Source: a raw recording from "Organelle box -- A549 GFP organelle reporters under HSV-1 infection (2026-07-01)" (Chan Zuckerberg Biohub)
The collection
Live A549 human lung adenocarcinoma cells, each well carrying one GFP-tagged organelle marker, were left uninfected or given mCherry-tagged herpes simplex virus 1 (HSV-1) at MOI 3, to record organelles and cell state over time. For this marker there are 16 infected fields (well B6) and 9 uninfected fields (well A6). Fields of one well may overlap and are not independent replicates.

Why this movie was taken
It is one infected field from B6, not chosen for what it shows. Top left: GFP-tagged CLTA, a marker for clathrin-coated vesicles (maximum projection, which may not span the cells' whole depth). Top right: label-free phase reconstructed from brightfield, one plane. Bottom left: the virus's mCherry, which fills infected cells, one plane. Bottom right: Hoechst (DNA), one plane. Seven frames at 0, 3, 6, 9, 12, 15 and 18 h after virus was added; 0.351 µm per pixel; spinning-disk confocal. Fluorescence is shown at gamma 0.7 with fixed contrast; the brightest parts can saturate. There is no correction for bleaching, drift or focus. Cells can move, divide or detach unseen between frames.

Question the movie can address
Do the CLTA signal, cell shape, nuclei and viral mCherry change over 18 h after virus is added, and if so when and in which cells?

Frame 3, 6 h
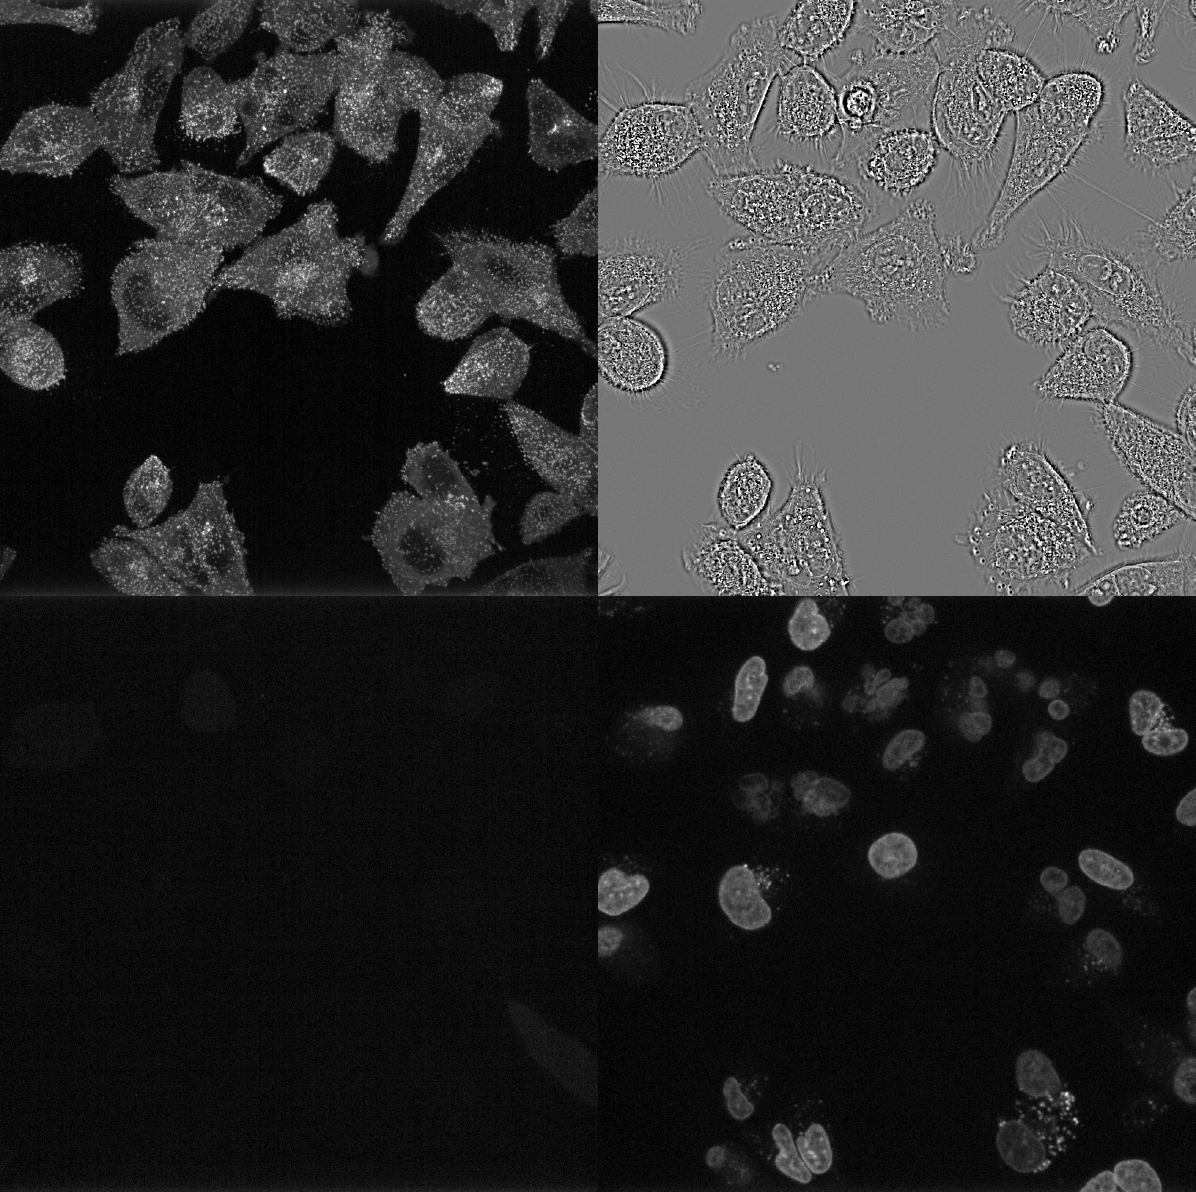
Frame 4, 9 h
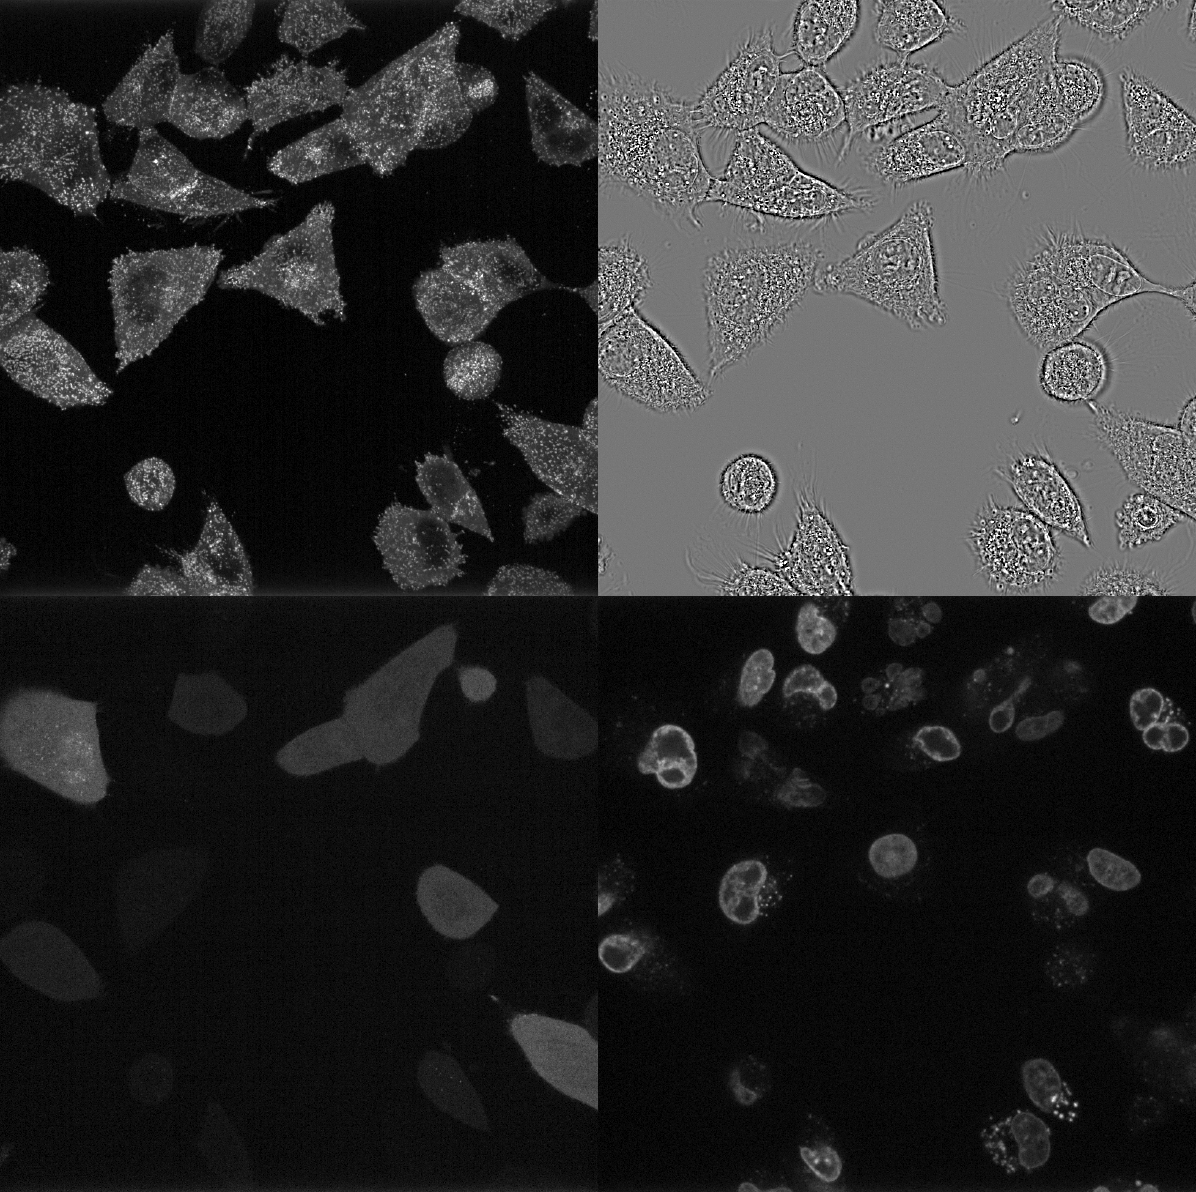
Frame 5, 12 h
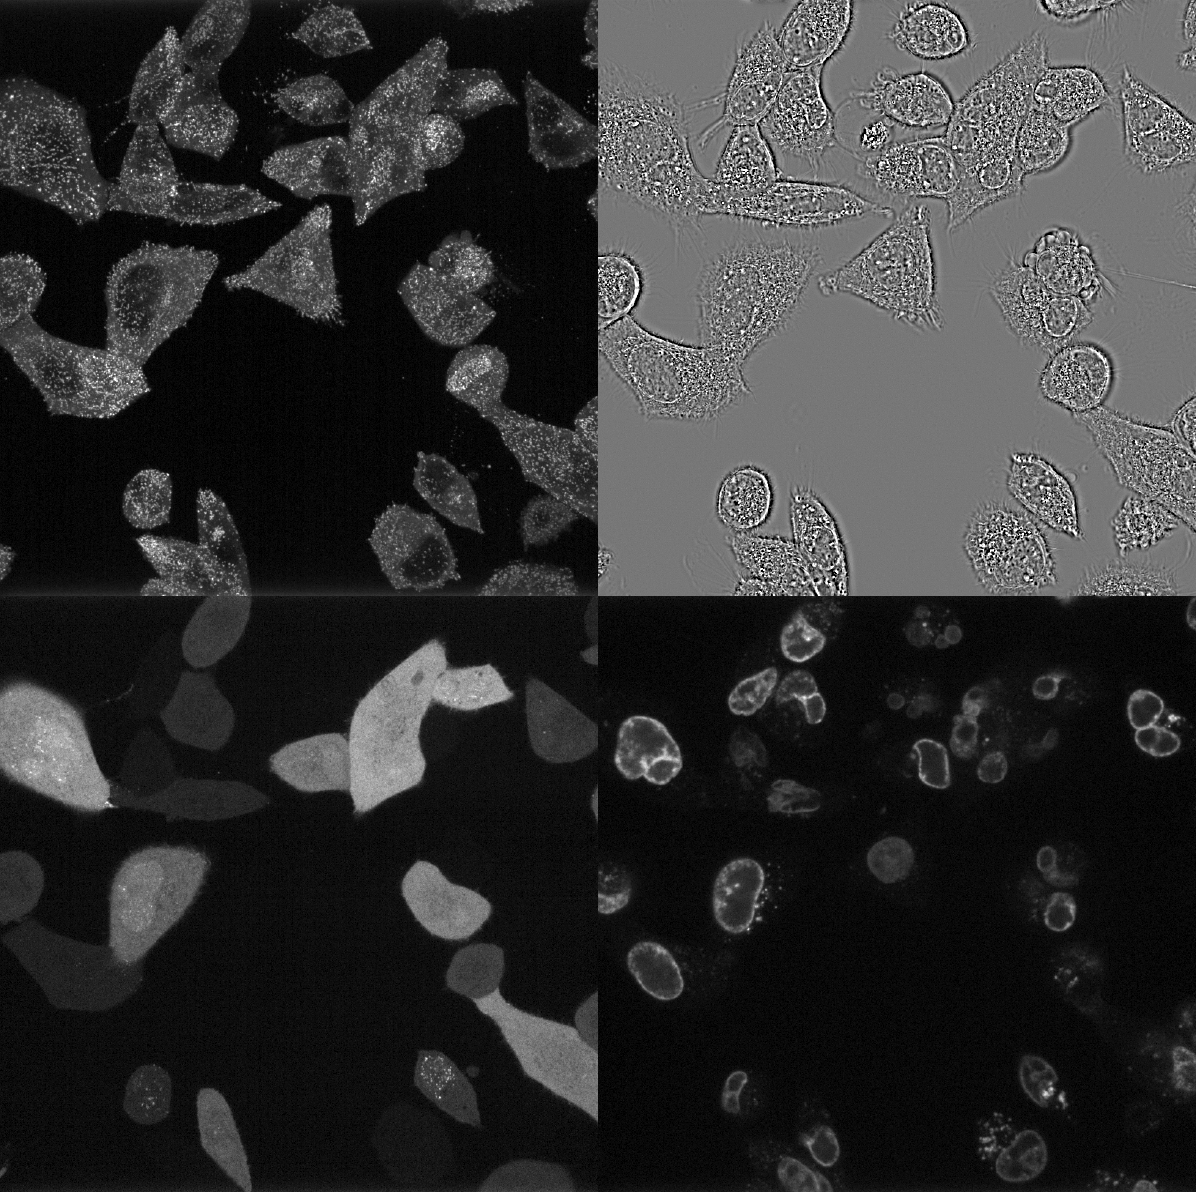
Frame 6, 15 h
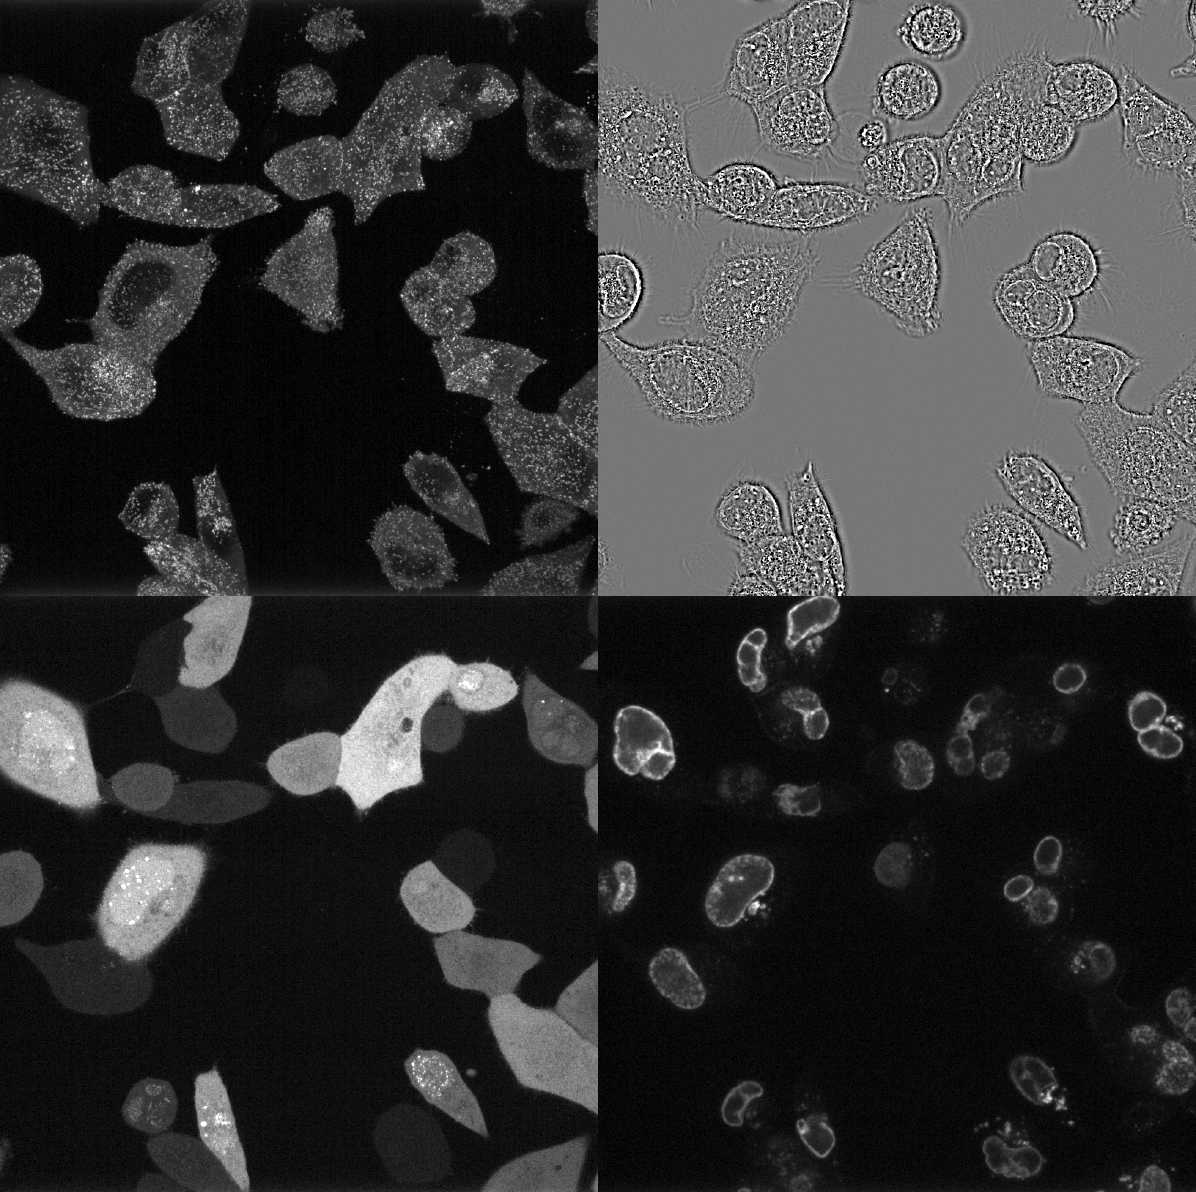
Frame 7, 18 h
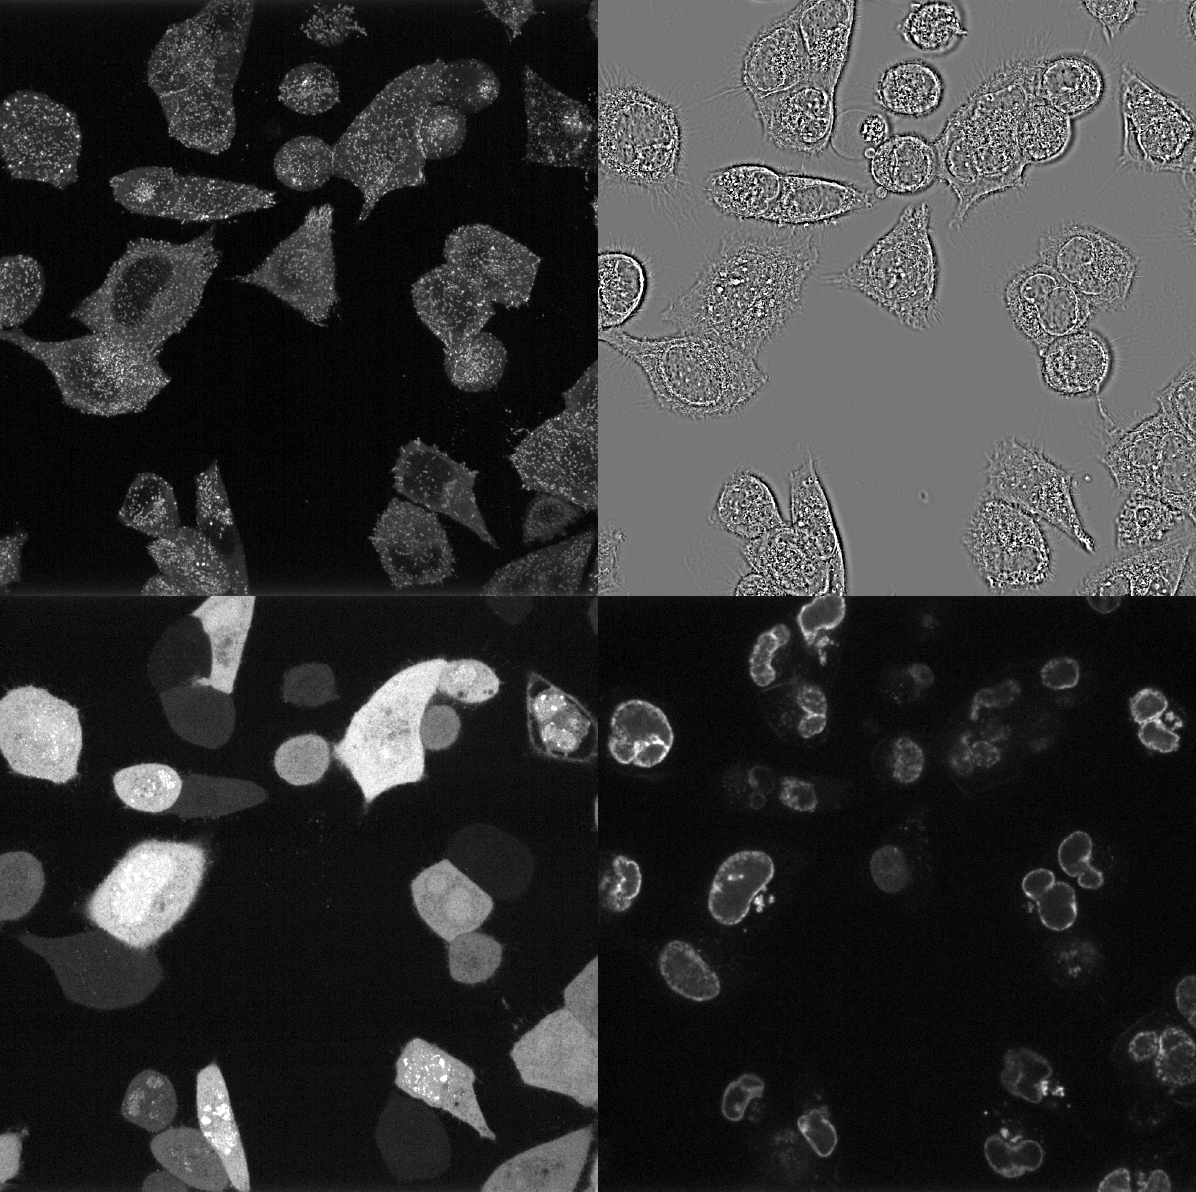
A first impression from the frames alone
Cytoplasmic mCherry and diffuse CLTA thin together while nuclear mCherry and clathrin puncta persist. Between 15 and 18 h the peripheral cytoplasm loses mCherry inside a thin labelled margin, while the two nuclei and their foci brighten about twofold. Diffuse CLTA falls by about half, yet CLTA puncta and a juxtanuclear cluster remain, and phase shows a dense core drawn in from the edge. Two unrelated proteins thinning together is not explained by nuclear import of viral protein alone. Inference: either soluble protein leaks through a damaged membrane while bound pools (coats, nuclear foci) stay, or the cytoplasm collapses inward and thins at the edge. It is one cell over one interval, and mCherry is a single plane.

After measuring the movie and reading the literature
One infected cell's contents draw inward
In one cell seen 15 and 18 hours after herpes virus was added, the contents came to form a compact core inside a nearly empty ring and a thin outer rim; this looks more like inward rearrangement than leakage, but no dye or depth test was possible.

What could not be tested comes first: there is no dye for membrane integrity, no z-stack and no finer time step, and the event is one cell over one interval.

What is seen. Late in HSV-1 infection cells usually round up. One binucleate A549 cell at the right edge keeps its outline between 15 and 18 h, but its contents form a compact core around the nuclei, separated by dark bands from a thin mCherry-positive rim. In the dark band mCherry goes 461 to 70 and diffuse CLTA 161 to 49, while puncta persist in reduced number (23 to 14) and nuclear mCherry rises 509 to 1147. The band was chosen for being dark, so these numbers describe it. Focus and saturation do not explain it, and field-wide CLTA drift is typically about 15%.

What is inferred. The first reader offered leakage or inward collapse. Leakage predicts dimming next to the nuclei. My first core sample was picked by brightness and is withdrawn. With discs placed on Hoechst or CLTA landmarks, blind to mCherry, mCherry rose in 5 of 6 and was flat in 1; diffuse CLTA at the Hoechst clump stayed within the drift (186 to 198, 176 or 158), but at the CLTA cluster fell with the larger discs. A hull mask between the nuclei went the other way (mCherry 452 to 315, CLTA 200 to 140), and fixed boxes were mixed. Both sample moving edges and miss part of the core, yet they lower my confidence. Non-punctate CLTA in a fixed polygon changed x0.86, as in the field. Phase shows a new edge at the core. I put inward redistribution at about 65% and leakage at about 18%.

Could the image format produce it? Partly. mCherry is one plane, so a rounded core above a flat skirt would show a dark band. CLTA is a maximum projection, so it does not give totals. Both channels and phase change together, so plane choice alone is unlikely. Whether the band is medium over a skirt or fluid inside compartments is open; phase texture in it did not become smooth.

It did not repeat: 1 of about 21 mCherry-positive objects in this field at 18 h, 0 of about 59 in three other infected fields, with all 53 detector hits there viewed. Two uninfected fields showed none, but they lack mCherry. Infection is therefore not shown to be the cause.

The record has no paper. The nearest paper opened, PMC6249643, describes HSV-1 cytopathic change in live cells; what is left as new is only this one moat-and-rim form. It is a lead, not a finding. Z-stacks with an impermeant dye at short intervals would settle it.

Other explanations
1. Leak of soluble protein through a damaged membrane, bound pools staying (about 18%, raised from 8%). For: peripheral diffuse signals fall; puncta and nuclear foci remain; hull sample fell in both channels. Against: landmark discs rise in mCherry in 5 of 6, rim keeps 319 beside a band of 70, and a leak alone does not predict sharp dark bands. A partial or just-started leak is not excluded.
2. Overlap or cell-in-cell, rim from another cell (about 8%). For: ring around a core; a neighbour touched at 15 h. Against: rim follows this cell's CLTA outline, both nuclei were in it at 15 h.
3. Projection or focal plane artefact (about 9%). mCherry is one plane: a cell that rounded up would look emptied at its edge if the plane passes above a flat skirt. CLTA maximum projection makes thickness and totals unreliable, and may not span the cell. Against it as sole cause: CLTA also falls in projection, phase changes too, and Hoechst sharpness is constant. The dark band itself could still partly be a plane effect, as in (a).
4. Nuclear import of viral protein alone: does not explain peripheral CLTA loss or the phase edge, but nuclear accumulation probably also occurs.

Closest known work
Nearest: PMC6249643 (opened at matching passages): live label-free tomography of HSV-1-infected HeLa cells. Same: HSV-1 cytopathic effect from 8-10 h, surface roughening at 16 h. Differs: no clathrin marker, no moat-and-rim form in the passages read; detailed shrinkage data there are for vaccinia.
PMC7948757 (opened at matching passages): staged HSV-1 infection; late rounding, blebbing, protrusions, indented nuclei. Differs: no emptying inside a preserved outline in passages read.
PMC9262197 (opened at matching passages): juxtanuclear vesicle concentration in HSV-1. Differs: no moat in passages read.
PMC9944300 (opened): giant vacuoles as inverse blebs in endothelium; physical analogue only.
PMC4859980 (opened): review of HSV and apoptosis/necroptosis; necroptosis includes membrane rupture, relevant to the leak rival.
PMC2882321 (opened): the words searched for (vacuol, contract, collapse, rounding) gave no match.
PMC4329815, PMC9267113 (not opened): methuosis, fluid-filled vacuoles, the latter in A549.
PMC11581322, PMC4807364 (not opened): polyomavirus vacuolization.
Left as new: only the moat-and-rim form with persisting clathrin puncta in one cell.

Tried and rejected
Leak: disfavoured, not excluded; core tests were mixed. Core sample in a check: withdrawn as circular. Fixed boxes and hull mask in a check: reported, judged poor because of cell movement and exclusion of the Hoechst clump. Focus change: not seen. Saturation: negligible. Field-wide CLTA drift: real, typically ~15%, too small for the ~70% peripheral fall. Automatic cell mask and first hole detector: failed and replaced. Phase texture: does not support clear fluid, but edge halos dominate.

